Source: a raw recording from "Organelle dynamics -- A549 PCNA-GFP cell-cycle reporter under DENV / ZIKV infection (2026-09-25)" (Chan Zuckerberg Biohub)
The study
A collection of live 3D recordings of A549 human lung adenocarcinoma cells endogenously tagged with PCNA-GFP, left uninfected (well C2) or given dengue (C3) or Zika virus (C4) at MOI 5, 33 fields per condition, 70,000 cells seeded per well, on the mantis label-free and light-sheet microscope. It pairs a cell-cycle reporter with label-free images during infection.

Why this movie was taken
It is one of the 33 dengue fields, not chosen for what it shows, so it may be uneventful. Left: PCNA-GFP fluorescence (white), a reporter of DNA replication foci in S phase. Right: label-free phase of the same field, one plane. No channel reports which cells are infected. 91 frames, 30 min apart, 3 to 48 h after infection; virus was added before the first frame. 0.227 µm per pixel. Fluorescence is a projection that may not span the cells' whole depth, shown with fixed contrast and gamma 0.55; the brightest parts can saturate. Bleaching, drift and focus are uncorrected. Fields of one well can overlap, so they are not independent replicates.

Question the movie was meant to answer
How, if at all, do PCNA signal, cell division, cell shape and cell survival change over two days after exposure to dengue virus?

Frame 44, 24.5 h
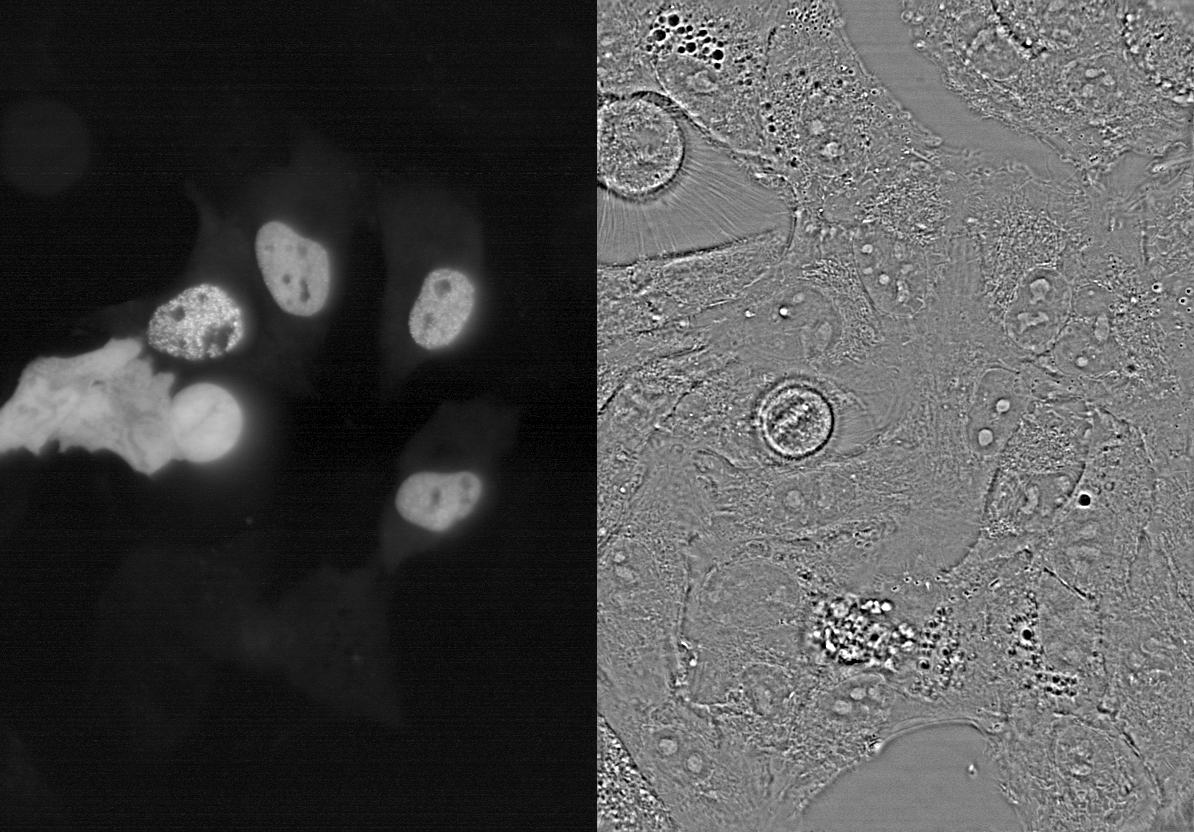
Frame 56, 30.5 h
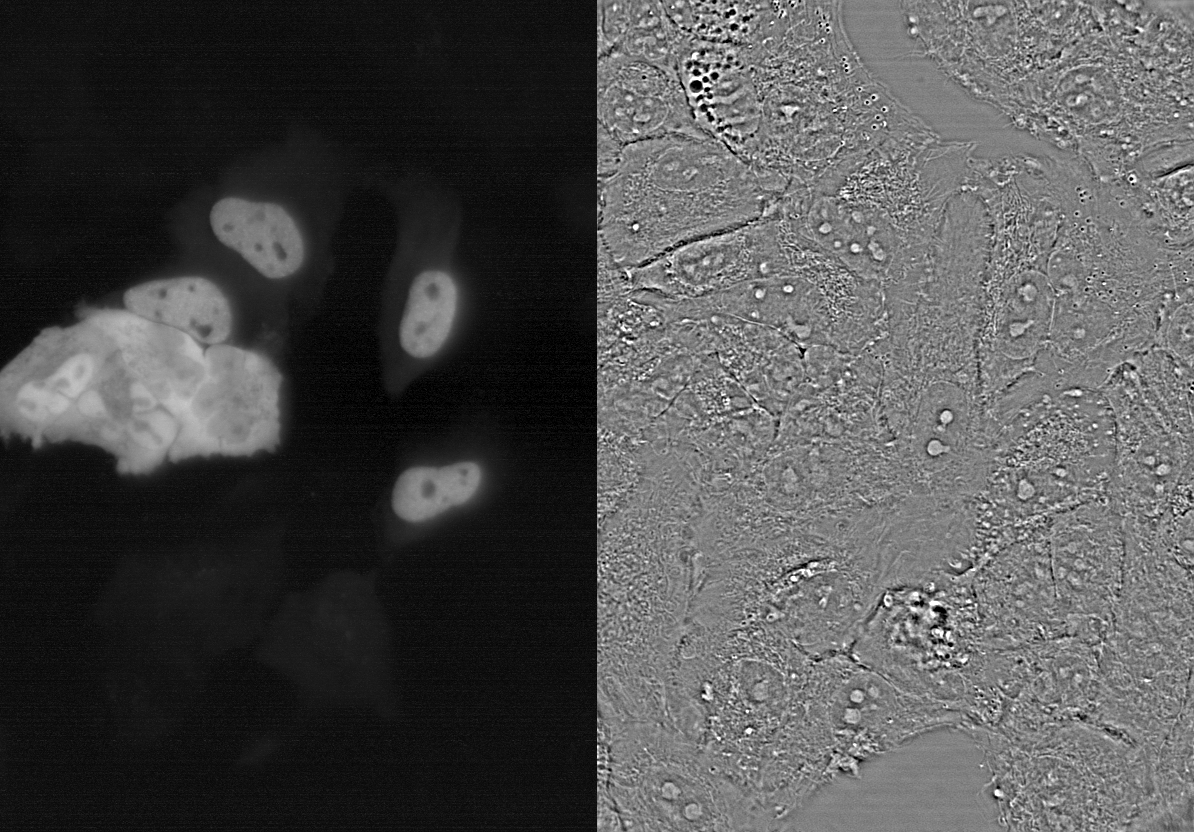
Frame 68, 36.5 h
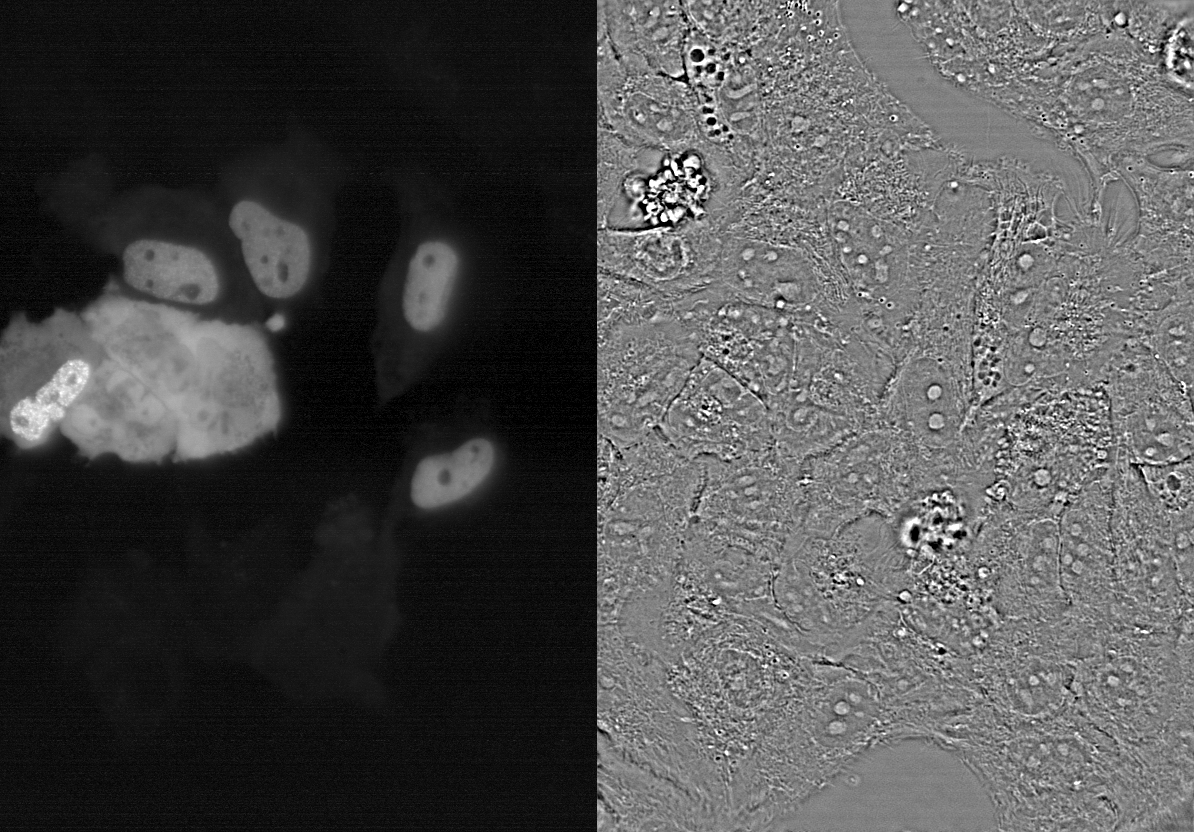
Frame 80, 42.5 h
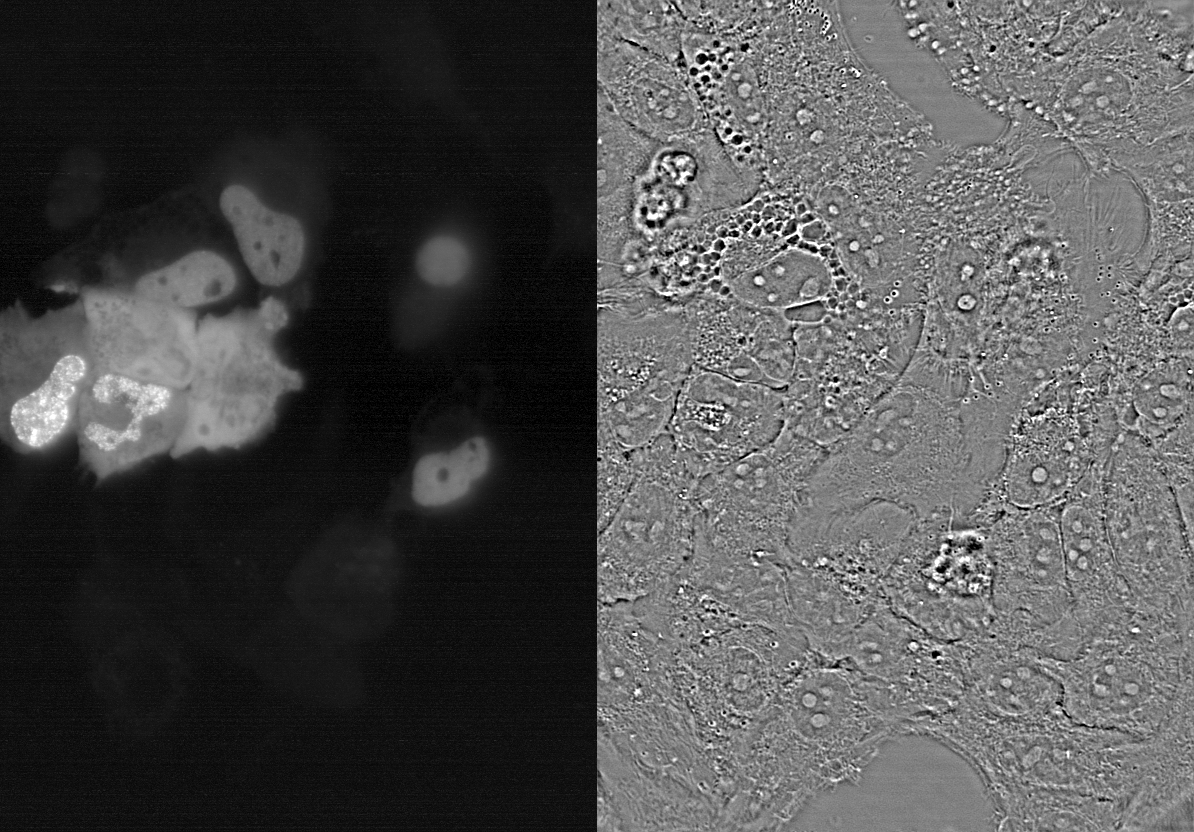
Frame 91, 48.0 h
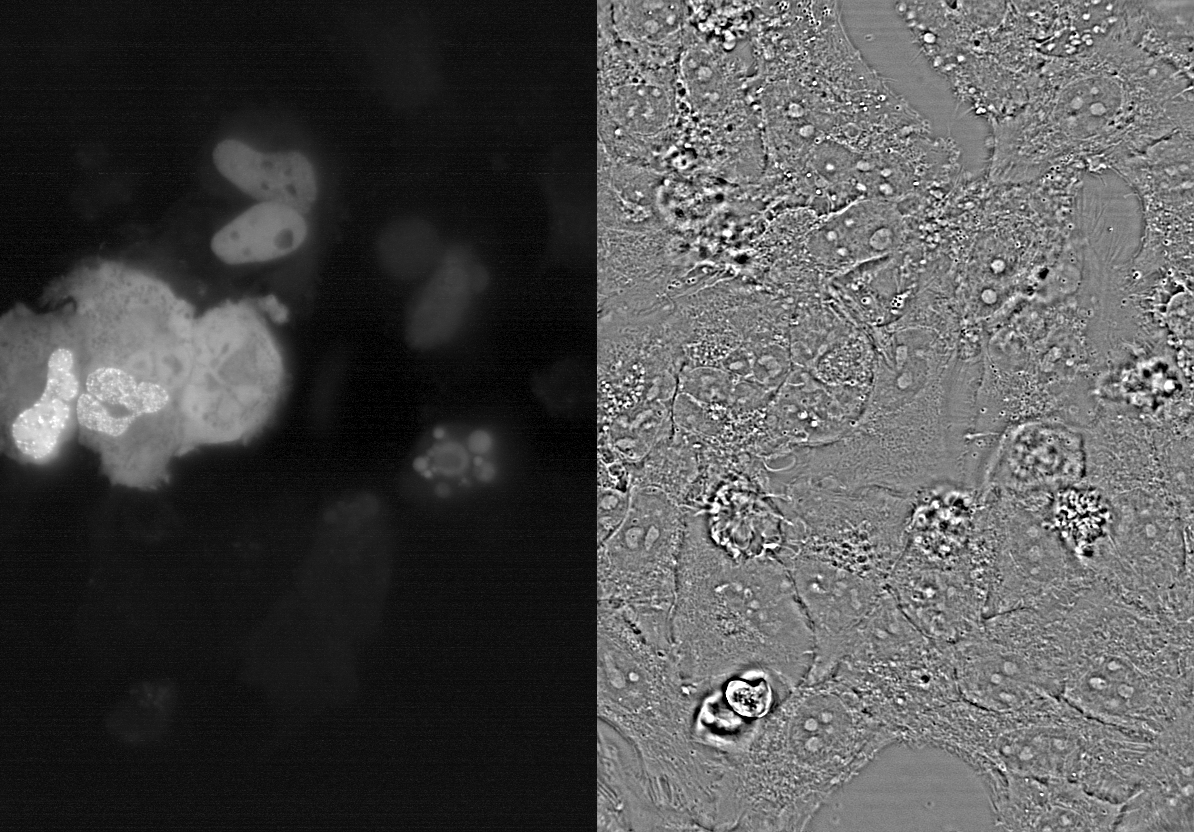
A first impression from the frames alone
Foamy vacuoles arise in a living cell next to a corpse and later clear, possibly corpse clearance. Seen: a fragmented dead body appears by 34 h close to this cell. At 35 to 36 h the nuclear edge facing it looks scalloped. From 40 h foam-like vacuoles fill the space between corpse and nucleus, and by 44 to 48 h the corpse is less distinct while vacuoles clear from around the still-intact nucleus. The notes treat the vacuolation as possible virus-driven membrane stress. Inference: the vacuoles could instead be phagosomes and lysosomes digesting corpse material, which would explain their position beside a corpse, their reversibility and the survival of the cell. Established: epithelial cells can engulf apoptotic neighbours. If so, some vacuolation in infected wells would be a secondary response to death rather than direct viral damage. Projection and focus limit the claim.

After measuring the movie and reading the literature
Dengue-exposed cells foam up; one fully cleared
In a dengue-exposed well, four lung cells were seen to fill with a honeycomb of clear bubbles within a few hours, and in one of them the bubbles vanished again while the dead cell beside it was still there, so the bubbles are unlikely to be mainly swallowed pieces of dead cells.

What could not be tested comes first: there is no infection marker, vacuole marker or 3D stack here, and no chance test of foam against nearby deaths was made.

Seen. A living, PCNA-positive cell beside the bright PCNA sheet fills with foam. Its cytoplasm looks ordinary at 38.5 h, shows vacuoles at 39.5-40 h and is packed with clear polygons by 41 h. They then merge and partly shrink by 48 h, with the nucleus intact. They are also holes in cytosolic PCNA, so they are inside the cell.

The first reader missed a second death. The touching neighbour retracts at 39.0 h and blebs at 39.5 h, and the foam cell spreads a lobe towards it. The body from 34 h stays outside the cell's outline in all overlays made.

Four honeycomb cells were found in three dengue fields of one well. In one of four, the second main-movie cell, no body touches it; it foams at both poles from 36 h and dies at about 40 h. In one of four, in DENV022, both poles foam at 26-26.5 h and clear by about 31-33 h although the adjacent corpse remains; the cell dies at about 46 h. The DENV266 cell foams from about 24.5 h and a dying body later occupies its place. These cases, and the lack of bright cargo, speak against corpse digestion as the main cause.

Against my reading: three of four cells have a body near them. Vacuole distances in the main cell do not clearly favour the far edge, and the nearest bin grows most by frame 77. The one Zika field shows no honeycomb, though Zika-infected myoblasts vacuolate in print. Whole-field blob counts rise in controls too.

The honeycomb was not seen in sampled frames of two uninfected fields, which do build round clusters, slowly. Specificity to dengue is unproven.

Inferred: abrupt swelling of ER or endolysosomal compartments in a stressed cell, which reversed fully in one of four. The most interesting rival keeps part of the first reader's idea: death or lysis next door triggers foam without being eaten. Timing fits two of four, including the collapse of a corpse's blister in DENV022, and fails in one. BK polyomavirus gives transient vacuoles mainly beside lysed cells. The foam is real and repeats; corpse clearance as its main cause is not supported, but extra uptake is not excluded.

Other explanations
1. Corpse engulfment and digestion (the reader's view), about 8% as the main cause. For: death of the touching neighbour at 39.0-39.5 h, lobe spreading towards it, projected overlap, near-body vacuole counts growing by frame 77. Against: far-edge vacuoles by frames 74-75, no bright cargo, 1 of 4 foam cells without a touching body, 1 of 4 clearing with the corpse still present. Extra corpse uptake cannot be excluded.
2. Non-digestive response to a neighbour's death or lysis (fluid, debris or virus uptake, or stretch), about 20%. For: 1 of 4 foams within 0.5-1 h of a contact death (main), and 1 of 4 as the adjacent corpse's blister fades and collapses at 24.5-27 h (DENV022); DENV266 has a nearby body, with timing not aligned. Against: 1 of 4 has no such touching event; bodies are common late, so coincidence is untested.
3. Ordinary A549 vacuoles, about 6%. For: an uninfected C2_0354 cell builds a large cluster with no corpse seen and keeps it to the end. Against: round and slow (count 7 to 60 over about 9 h), not a fast polygonal foam. Only two controls were seen.
4. Focus or display artefact, about 2%. Against: phase and PCNA agree over many frames.
The remaining few per cent is none of these.

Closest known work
NEAREST OPENED: PMC11581322 (passages). BK polyomavirus causes transient vacuolation of renal epithelial cells; a late wave mainly affects direct neighbours of lysed cells; vacuoles are enlarged acidic endo-/lysosomes. Same: transient foam, sometimes beside dead cells. Differs: other virus and cell, marker-proven origin, massive viral uptake. Left as new: a live record of the honeycomb in a dengue-exposed A549 well, with one full reversal.
PMC7508361 (opened by passages): ZIKV-infected human myoblasts show strong vacuolation, read as paraptosis; it cites Monel et al. 2017 (EMBO J; not opened) for massive ZIKV vacuolation. Same: flavivirus and vacuoles at about 48 h. Differs: ZIKV, EM at fixed times; no reversal in the passages read.
PMC9555206 (abstract opening only): ZIKV vacuoles in neural progenitors as a signature of paraptosis.
PMC8121593 and PMC1082913 (abstract openings only): dengue exposure with vacuolation of monocytes; phagocytes, not epithelium.
PMC5712531 (abstract opening only): epithelial cells can engulf apoptotic cells, so the reader's idea is plausible in general.
PMC7179685 (opened, no match for the words sought): not informative.

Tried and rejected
A whole-field dark-blob count did not separate dengue from control: it rises in every movie (for example control C2_0354 from 27 to 256) because it also marks cell borders, debris and round vacuoles. This counts against any claim of more vacuoles in dengue overall. Local box counts rise with foam I can see but also detect the control's round vacuoles, and the second main cell's box reaches 39 during its death; honeycomb shape was judged by eye, not blind. PCNA texture by position was too noisy to time onset. Vacuole-to-body distances have small counts, a comparable background before foam, and a body mask that merges with foam at frame 76. DENV266's foam cell is at the field edge, so its neighbours are partly unseen.

Data form: phase is one plane, so a vacuole or body out of plane is missed, and apparent onset order or body fading can be focus. Fluorescence is a projection, so body-cell overlap cannot tell inside from above. Foam itself is unlikely to come from either, being seen in both channels. The 3D stack was not available.

